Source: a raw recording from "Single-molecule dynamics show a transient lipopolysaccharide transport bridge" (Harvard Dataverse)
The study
The authors follow single dye-labelled subunits (LptA, B, C, D or E) of the machine that carries lipopolysaccharide from the inner to the outer membrane, in bacteria inferred to be live Escherichia coli. Some sets compare cells with and without induction of extra proteins.

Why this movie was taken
It is one of many raw recordings, a control without arabinose for cells carrying arabinose-inducible extra wild-type LptC. Yellow to white: labelled LptB, the cytoplasmic ATPase of the inner-membrane complex (tag and dye unknown), by TIRF, which lights only the cell side next to the coverslip. Blue: cell bodies from one inverted phase-contrast still taken about 25 s earlier and repeated in every frame; it cannot show change and may be offset. 150 frames, 0.10 s apart, 0 to 15.2 s of a 51 s recording; no stimulus. The view is a spot-rich 30.7 µm square crop, 0.080 µm per pixel, lightly smoothed, background-subtracted, with fixed contrast; the brightest objects saturate. No bleach or drift correction. Spots can vanish by bleaching, blinking or leaving the lit zone; some may be dye on the glass. Brightness and spot counts cannot be compared between movies.

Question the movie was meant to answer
How do single LptB molecules behave over time without induced extra LptC, for comparison with induced cells?

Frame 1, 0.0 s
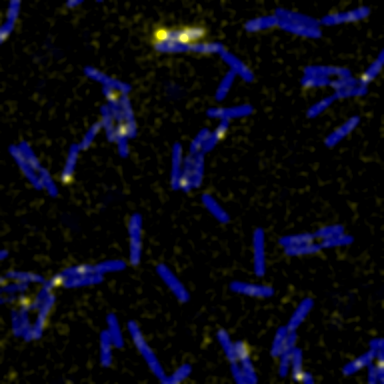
The rods are probably live E. coli, whose envelope must constantly receive new lipopolysaccharide. In earlier work, two LptB subunits hydrolyse ATP beneath the inner-membrane proteins LptF and LptG, which extract lipopolysaccharide from that membrane. LptC, anchored beside them, passes it to a periplasmic LptA bridge leading to LptD and LptE in the outer membrane. LptB never leaves the cytoplasmic side, but its motion can report on the machine: an unbridged complex should drift in the inner membrane, whereas one tied to the nearly immobile outer membrane should stay put. LptB outside a complex would move faster still and blur. This control asks how LptB behaves without induced extra LptC.

At the start, detectable LptB is sparse: many cells show no distinct spot, and others carry one or two compact ones, several near cell ends or where cells touch. Their compactness suggests those molecules move little within one exposure, but a single frame cannot distinguish bridged from slowly drifting complexes. A few spots lie at cell edges or in gaps, so dye on the glass or offset from the earlier outline remains possible. One rod near the top holds two saturated foci plus spread signal, too much for single-molecule reading; it is perhaps a damaged, dye-filled cell.

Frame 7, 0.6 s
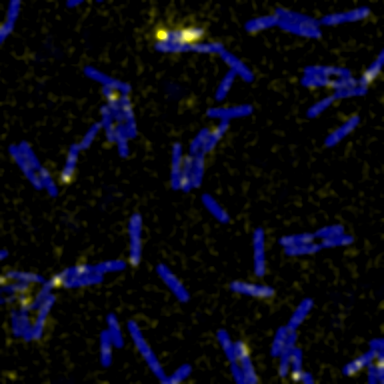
LptB molecules in these uninduced cells already show different mobilities. Some hold position for the whole 0.6 s: one at the free end of a rod left of centre, and one where cells meet at lower left. That fits complexes bridged to the outer membrane, but dye on the glass would look the same, as it may for the steady spot in a gap of the upper-left cluster.

Others move. At a cell junction near the centre, one LptB stays put until 0.3 s, shifts about 0.4 µm along the cell by 0.4 s, and is gone at 0.6 s. In the upper-left cluster, another creeps and blurs before vanishing at 0.4 s. Release of a bridge followed by drift in the inner membrane could explain the first, though one step proves little; both losses could be bleaching, blinking or leaving the lit zone.

In the saturated rod, one focus stays while others shift and a third briefly appears, so a uniformly dye-filled cell now seems less likely.

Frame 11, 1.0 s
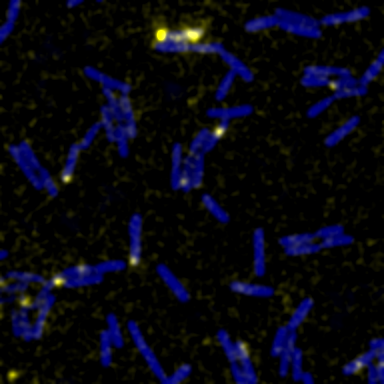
Some LptB molecules stay in place while others are seen only briefly. The ones at the free rod end left of centre and at the lower-left cell junction have now held for the full second, still consistent with bridging to the outer membrane. That stillness is not proof: an equally fixed spot near the lower-left corner lies off any outlined cell and is probably dye on the glass. The steady spot in the upper-left gap is gone by 1.0 s, as expected if one dye bleached or blinked, wherever it was attached.

Near the central junction, weak signal sharpens into a bright LptB spot at 0.9 s and holds. A mobile complex may have slowed or entered the lit zone, or a dye may have left a dark state. If this is the molecule lost earlier, that loss need not mean release. Another spot, on the rod just above, lasts only one frame, too short to judge its motion. In the right-hand cluster, an LptB spot appears at 0.8 s and stays nearly still to 1.0 s.

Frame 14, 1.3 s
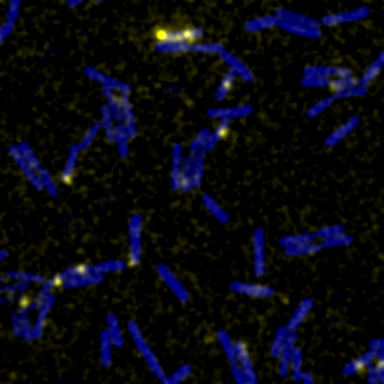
LptB continues to show a range of mobilities without induced extra LptC. The molecules at the free rod end left of centre and the lower-left junction have now held for 1.3 s, still consistent with bridged complexes. Beside that junction, another LptB sharpens by 1.1 s and then stays put. The central-junction molecule remains compact but jitters, ending about 0.25 µm away, while the rod-end spot barely moves. Stage drift therefore cannot explain its motion; a slowly drifting inner-membrane complex is possible, or a loosely held one.

In the right-hand cluster, the nearly still LptB dims and its signal is spread by 1.3 s. It may have begun moving, but fading or several dim molecules would look similar. On a rod below the upper bent chain, an LptB signal emerges at 1.2 s and becomes compact at 1.3 s, too late to judge its motion.

The off-cell spot near the lower-left corner flickers and is almost lost at 1.3 s, while the spot in the upper-left gap, dark at 1.0 s, is dimly back at 1.2 s. Fixed dyes here evidently blink, so sudden loss alone is no evidence that a bridge has broken.

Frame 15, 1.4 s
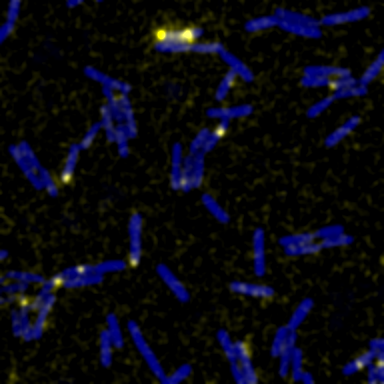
One LptB subunit may have shifted within the inner membrane, while others remain confined. On the rod below the upper bent chain, the compact signal of 1.3 s is replaced by a much dimmer one about 0.3 µm away, near the cell edge. One molecule drifting, probably in a complex without a bridge, could do this. It could also have moved partly out of the lit zone along the curved membrane, or bleached while another, dim molecule appeared.

In the right-hand cluster, LptB is compact again, at one side of the patch that looked spread at 1.3 s. The spreading was therefore brief and no longer supports sustained release; a short excursion, or dimness making the spot look broad, fits better.

The central-junction molecule shifts back only about 0.15 µm, so it looks more like confined jitter than steady drift. The rod-end and lower-left-junction molecules still hold. In the saturated rod, the second focus brightens, but several labelled molecules may contribute there.

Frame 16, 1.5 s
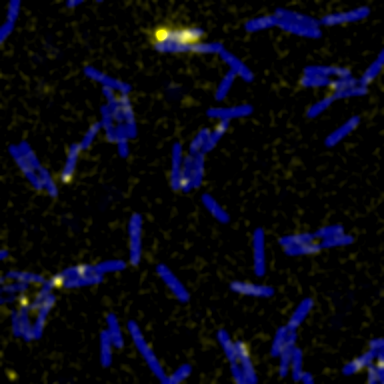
LptB at the central junction is probably still mobile in the inner membrane. It dims, spreads and shifts about 0.3 µm toward the crosswise rod, while the molecules at the lower-left junction and at the end of the chain below the upper-left cluster hold. This is larger than its last step, so the confinement suggested at 1.4 s looks less secure. Motion within one exposure would smear the signal, but dimming also makes its position less certain.

Off the cells near the lower-left corner, the spot that almost vanished at 1.3 s brightens again in the same place. A blinking dye fixed to the glass explains this best, and it shows that a molecule can go dim and return without moving.

LptB at the lower end of the isolated upright rod vanishes in one frame, and the dim signal below the upper bent chain is also gone. Either could be blinking, bleaching or leaving the lit zone, so neither shows bridge release.

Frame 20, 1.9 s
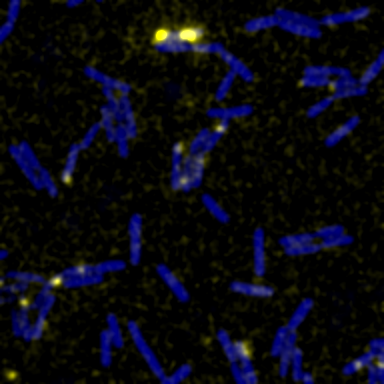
LptB at the central junction now looks more confined than at 1.5 s. It dims at 1.6 s, then is compact again from 1.7 to 1.9 s near its 1.5 s position beside the crosswise rod. A slow inner-membrane complex that pauses, perhaps on joining a bridge, fits, but so does jitter made to look larger by dimming, so I would soften the earlier "probably still mobile". The molecules at the chain's free end and the lower-left junction still hold.

Elsewhere LptB may be moving faster. In the short rod lying crosswise at lower right, faint signal spreads along the cell and its brighter part shifts from one half toward the other by 1.8 s. Unbridged complexes or free LptB could do this, though several dim molecules blinking would look similar.

In the central cluster, LptB becomes visible at the upper end of the left upright rod, faintly at 1.8 s and clearly at 1.9 s, while diffuse signal appears on a neighbouring cell. Both are too new to classify.

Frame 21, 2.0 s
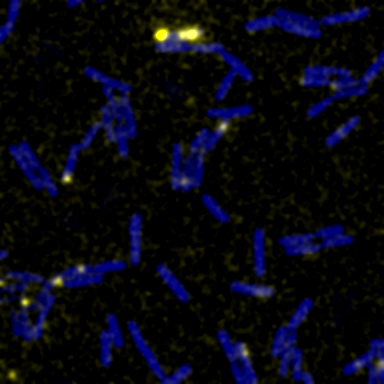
LptB at the upper end of the left upright rod in the central cluster is lost within one frame, after being seen for only about 0.2 s, and the diffuse signal on the neighbouring cell fades with it. A mobile complex, or LptB outside a complex, could cross the lit zone this quickly, but blinking or bleaching would look the same. Another LptB at the cluster's lower end stays put, so a general loss of focus is unlikely.

The central-junction molecule steps about 0.25 µm toward the crosswise rod but remains compact. The molecules at the chain's free end and the lower-left junction barely move, so this is not stage drift. Its recent pause therefore looks less like stable bridging; slow inner-membrane motion or loose tethering both remain possible.

In the short crosswise rod at lower right, LptB signal now lies mainly in one half, still broad. That continues the earlier shift, but cannot separate one moving molecule from several blinking ones.

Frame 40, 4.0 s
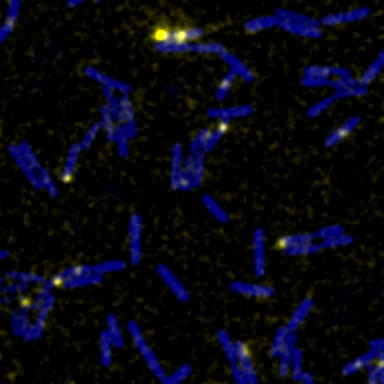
LptB at the central junction now looks confined. It stays within about 0.2 µm beside the crosswise rod from 2.0 to 4.0 s, and once bright and compact, from 2.8 s, it is about as still as the chain-end molecule, so my 2.0 s doubt about a stable hold was premature. Joining a bridge could do this, though earlier jitter may partly reflect dimness. The chain-end and lower-left-junction molecules also hold.

In the isolated upright rod, LptB signal is at the lower end at 2.7–3.1 s, about 2.2 µm up the cell at 3.4–3.5 s, then gone. Inner-membrane proteins of E. coli typically diffuse at about 0.1–0.4 µm² per second (PMC4276291), too slowly for that trip, and free LptB should not look compact at both places, so two separate molecules are likeliest. LptB appearing by 3.7 s on the branch rod below the bent chain shifts only about 0.3 µm by 4.0 s, compatible with slow inner-membrane drift.

At one end of the paired rods at right, LptB is seen at 2.7–3.2 s, is absent until 3.8 s and is back within about 0.3 µm at 4.0 s, so blinking is likely. The nearly still LptB of the right-hand cluster fades away after 3.5 s.

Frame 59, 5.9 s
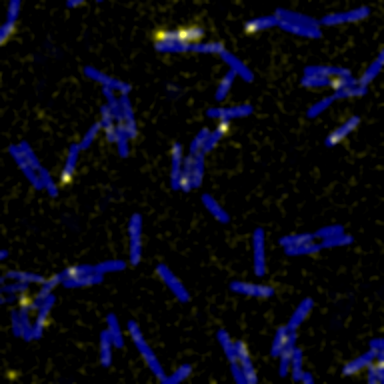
LptB shows both lasting confinement and slow movement without induced extra LptC. The central-junction and chain-end molecules vary by only about 0.05 µm through 5.9 s, consistent with bridged complexes. At the lower-left junction, LptB stays in place until 4.9 s and is gone in the next frame. It did not wander first, so bleaching or blinking is likelier than bridge release.

In the lower-right corner, LptB holds partway along a rod until 4.3 s. Its signal stretches toward the rod's free end at 4.4 s, and from 4.5 s a compact spot holds there, about 0.9 µm away. One complex released and recaptured would fit, since the first site empties as the second fills, though two molecules remain possible.

On the branch rod below the bent chain, LptB moves about 0.6 µm along the cell between 4.7 and 5.2 s, supporting the slow drift suggested at 4.0 s, then is lost. In the lower-right branched cluster, LptB creeps about 1.2 µm along the cells from 4.2 to 5.5 s, with dim gaps, then slips about 0.5 µm back by 5.9 s, also compatible with an unbridged inner-membrane complex. In the left upright rod of the central cluster, LptB reappears near its upper end by 5.0 s and stays, so its loss at 2.0 s may have been blinking.

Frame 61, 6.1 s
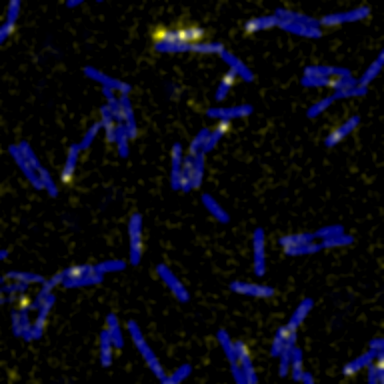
LptB shows drift and confinement side by side in these uninduced cells. In the lower-right branched cluster, the LptB that had slipped along the cells by 5.9 s moves about 0.5 µm back by 6.1 s, close to where it was at 5.6 s. It looks smeared at 6.0 s, as motion within one exposure would produce. Such reversal fits diffusion better than directed movement. In the short oblique rod below the right-hand cluster, LptB creeps about 0.3 µm from near the cell end toward mid-cell, dimming and spreading. Unbridged complexes in the inner membrane would fit both, while the central-junction and chain-end molecules stay put.

On the branch rod below the bent chain, LptB becomes bright and compact within 0.2 s and holds its place from 6.0 to 6.1 s. The molecule lost after 5.2 s may have left a dark state, or another may have been captured. LptB at the upper end of the left upright rod in the central cluster disappears by 6.0 s without visible wandering, so this second loss again favours blinking or bleaching over bridge release.

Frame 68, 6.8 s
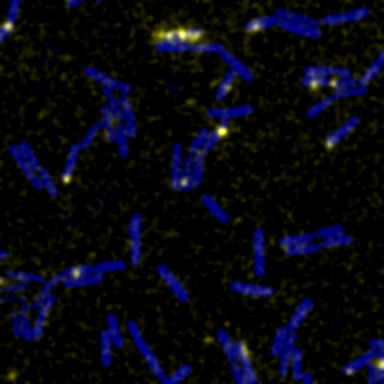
LptB switches between holding and moving in these uninduced cells. The central-junction molecule holds within about 0.05 µm until 6.6 s, then shifts about 0.35 µm away from the crosswise rod by 6.8 s, staying bright and compact. The chain-end molecule barely moves, so this is not stage drift. Loss of a bridge followed by slow inner-membrane drift would fit, making the long-lived confinement I inferred reversible, though loose tethering remains possible. On the branch rod below the bent chain, LptB wanders within about 0.4 µm until 6.5 s, then moves about 0.6 µm along the cell by 6.8 s, dimming; it looks mobile throughout.

In the oblique rod below the right-hand cluster, LptB returns about 0.7 µm to the cell end and sharpens by 6.7 s, suggesting back-and-forth diffusion with a pause. In the lower-right branched cluster, the LptB that moved back stays within about 0.2 µm until 6.4 s, then fades by 6.6 s; brief capture followed by bleaching or blinking is possible. A second LptB sharpens in the right-hand cluster at 6.6 s, too recently to classify.

Inside the lower-left cluster, a spot fixed since the start dims at 6.4 s and is gone at 6.5 s without wandering, as a bleaching or blinking dye would be, whether on LptB or on the glass.

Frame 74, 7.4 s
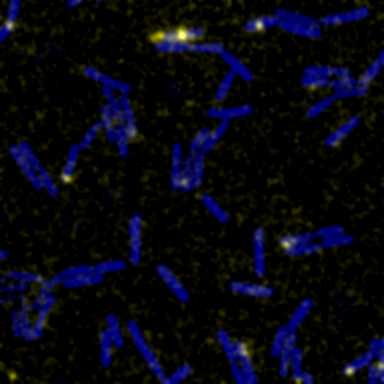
LptB at the central junction keeps moving slowly after its long hold. In small, uneven steps it travels about 0.4–0.5 µm farther along the cell, away from the crosswise rod, between 6.8 and 7.3 s, while the chain-end molecule barely moves. This supports the 6.8 s reading that a long hold can give way to drift, probably as a complex without a bridge. It stays compact and bright until 7.3 s and is gone at 7.4 s, so bleaching or blinking is likelier than gradual departure from the lit zone.

In the right-hand cluster, both LptB molecules dim by 7.1 s, reappear within about 0.2 µm at 7.2 s and fade again, which suggests confinement with intermittent visibility. LptB in the oblique and branch rods becomes too faint to follow.

At one end of the paired rods at right, LptB is seen at 7.0 s, is lost at 7.1 s and sharpens by 7.4 s; blinking or repeated visits could explain this.

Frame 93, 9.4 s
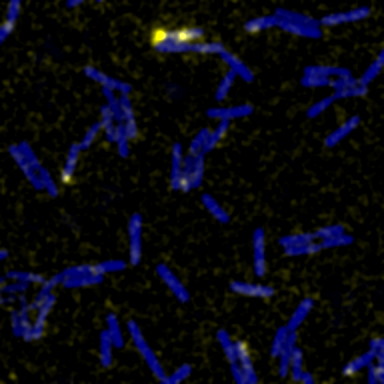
LptB near the central junction probably survived its 7.4 s loss. A spot returns close to the same place by 7.8 s, dims to invisibility by 8.4 s, and is back within about 0.2 µm at 8.8 s. That favours a blinking dye over the bleaching I allowed earlier, though replacement by another molecule is possible. The repeated position suggests a pause after its drift. By 9.1 s it lies about 0.6 µm away at the cell's edge, then nearly disappears, so any renewed hold was brief; rebinding and release of a bridge could explain this, as could pauses in free membrane diffusion.

The chain-end molecule and the one at the central cluster's lower end stay put throughout, consistent with long-lived bridging and against stage drift. In the packed rods beside the lower-left cluster, LptB appears by 7.8 s, fades, returns at 8.7 s and then moves about 0.9 µm along the cell by 9.1 s, visible in every frame of that run. An unbridged inner-membrane complex fits, but whether this is the molecule seen at 7.8 s is uncertain.

In the saturated rod, the end focus is almost dark at 8.4 s and saturates again at 9.4 s, so its emitters blink.

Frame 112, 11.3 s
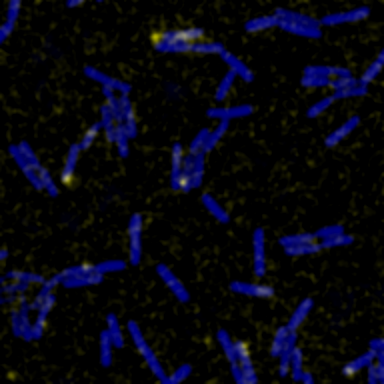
LptB again alternates between holding and moving. In the packed rods beside the lower-left cluster, two LptB spots lie about 0.5 µm apart at 9.9 s, and until 11.3 s the signal flickers among positions within about that distance. The complex that drifted by 9.1 s may have slowed, but with two blinking molecules so close, capture by a bridge cannot be claimed.

On the branch rod below the bent chain, LptB emerges faintly at the free end at 10.1 s, stays near there from 10.4 to 10.9 s, lies roughly 0.6 µm up the cell at 11.0 s and is gone at 11.1 s. A short hold followed by inner-membrane movement is plausible, but the loss may be bleaching or blinking. LptB near the central junction reappears at 9.7 s, then stays unseen from 10.0 s; this longer gap makes bleaching or departure likelier than before.

The chain-end and central-cluster molecules hold throughout. Farther up the chain, an LptB spot appears abruptly at 11.2 s, as a dye leaving a dark state would. In the saturated rod, the end focus falls to less than half between 9.4 and 9.6 s, ending a brief flare, and the second focus weakens by 11.3 s, consistent with several labels bleaching, blinking or dispersing.

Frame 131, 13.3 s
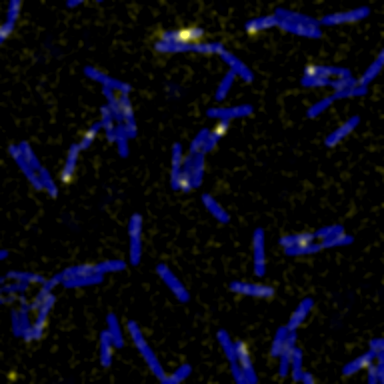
LptB near the central junction is visible again and still moving slowly. From 11.6 s it moves about 0.5 µm inward from the cell edge by 12.2 s, pauses, then shifts roughly 0.3 µm back toward the crosswise rod by 13.3 s, brightening but staying compact. An unbridged inner-membrane complex fits better than a stable hold. If it is the same molecule, the long dark gap was blinking or a temporary exit from the lit zone, so bleaching, which I favoured at 11.3 s, is less likely; a replacement remains possible.

The chain-end and central-cluster molecules hold, and another LptB farther up that chain also stays put throughout, consistent with bridging. In the packed rods beside the lower-left cluster, the LptB signal shifts and stretches within about 0.6 µm, as two neighbouring molecules could make it do, and only a faint spot remains from 12.9 s, which favours bleaching or blinking over release.

In the lower-right corner, LptB holds at a rod's free end to about 12.4 s, is seen dimly partway along the rod at 12.5–12.9 s, and by 13.3 s lies about 1.3 µm away. The intermediate positions favour release and slow diffusion of one complex, though a second molecule is not excluded. In the paired rods at right, LptB becomes clear at 13.1 s, too recently to classify.

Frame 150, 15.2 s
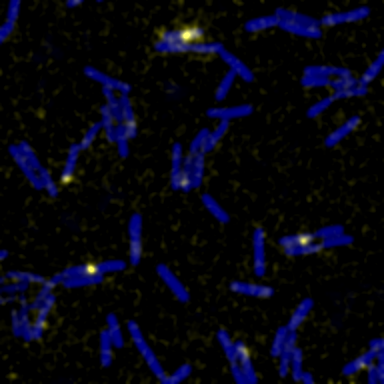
LptB in the paired rods at right settles at a fixed-looking place. It wanders over roughly 0.6 µm until 14.4 s, then from 14.5 to 15.2 s it brightens and becomes as still as the chain-end molecule. Capture of a drifting complex by a bridge would look like this, though under a second of stillness is short, and a dim spot is located less well.

In the packed rods beside the lower-left cluster, faint LptB signal flickers at one place until 14.8 s. At 14.9 s a bright spot lies roughly 0.3 µm away, and it is still within that distance at 15.2 s. A complex pausing in the inner membrane fits, though the brightening could be a dye leaving a dim state or a second molecule.

The LptB near the central junction creeps about 0.2 µm further, then is unseen from 14.3 s. The LptB farther up the chain vanishes by 14.0 s without visible wandering, and the one at the end of the right-hand cluster fades over about 0.4 s and is lost by 14.6 s; both favour bleaching or blinking over release. The chain-end and central-cluster molecules hold, consistent with bridging.

In the saturated rod, the main focus is lost by 13.9 s and returns in place by 14.9 s. Fewer emitters may dominate it than I assumed.

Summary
In earlier work, LptB hydrolyses ATP beneath LptF and LptG, powering lipopolysaccharide extraction from the inner membrane; LptC and an LptA bridge carry it to LptD and LptE (PMC9972910). LptB stays on the cytoplasmic side, but its mobility can suggest whether its complex is bridged.

In this movie, sparse LptB molecules fell broadly into still and moving behaviour. The chain-end and central-cluster spots varied by only about 0.05 µm from 0 to 15.2 s, as bridged complexes should, and they argue against stage drift. LptB at the central junction jittered until 2.0 s, held until 6.6 s, then drifted about 0.75 µm along the cell by 7.3 s. A spot that was probably the same molecule reappeared from 7.8 s, with gaps, and was unseen from 14.3 s. Other molecules moved back and forth, as in the lower-right branched cluster (4.2–6.1 s) and on the branch rod (4.5–6.8 s). While moving, these spread at roughly 0.1 µm² per second, in the range of E. coli inner-membrane proteins (PMC4276291). Faster transits were not resolved. Many molecules vanished without wandering, favouring bleaching or blinking over bridge release.

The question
The movie answers partly. Without induced extra LptC, LptB includes long-confined molecules (chain end, 0.0 to 15.2 s) and slowly mobile ones (central junction, 6.6–7.3 s). Switching occurs in both directions: hold to drift at the central junction at 6.6 s, a probable move between two holding sites in the lower-right corner at 4.4 s, and wandering to stillness in the paired rods at 14.5 s. Bridging explains the holds, but the movie cannot prove it: the off-cell spot near the lower-left corner is just as still, and in an induced recording of the same set some off-cell spots last the full 15 s. Blinking breaks tracks, so bound fractions and lifetimes cannot be read by eye. Any effect of extra LptC needs quantified tracks from many induced and uninduced cells.

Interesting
1. Several persistent LptB spots lay at cell ends or contacts, including the chain end throughout, the lower-left junction until 4.9 s and a rod's free end in the lower-right corner from 4.5 to 12.4 s. Machines might be retained there, or curvature and glass-bound dye could mislead. Confidence is low. Mapping many tracks onto simultaneously imaged outlines, with unlabelled-cell controls, would test it.

2. LptB at the central junction left a hold of over four seconds and drifted while bright. Bridges may come apart while the inner-membrane complex survives, although loose tethering is possible. I am fairly sure of the motion, less of its cause. Two-colour tracking with LptD would test it, as would tracking after blocking lipopolysaccharide synthesis, which in earlier work led to loss of LptA and LptD, read as bridge disassembly (PMC8727689).

3. One rod carried far more signal than its neighbours. Its end focus faded from about 5.7 s, was nearly dark at 8.4 s, flared at 9.4 s and dropped again, while the second focus lasted longer. LptB might be clustered, or the cell unusually labelled or damaged. Confidence is low. A viability stain, bleaching-step counts and a dye-only control could separate these.

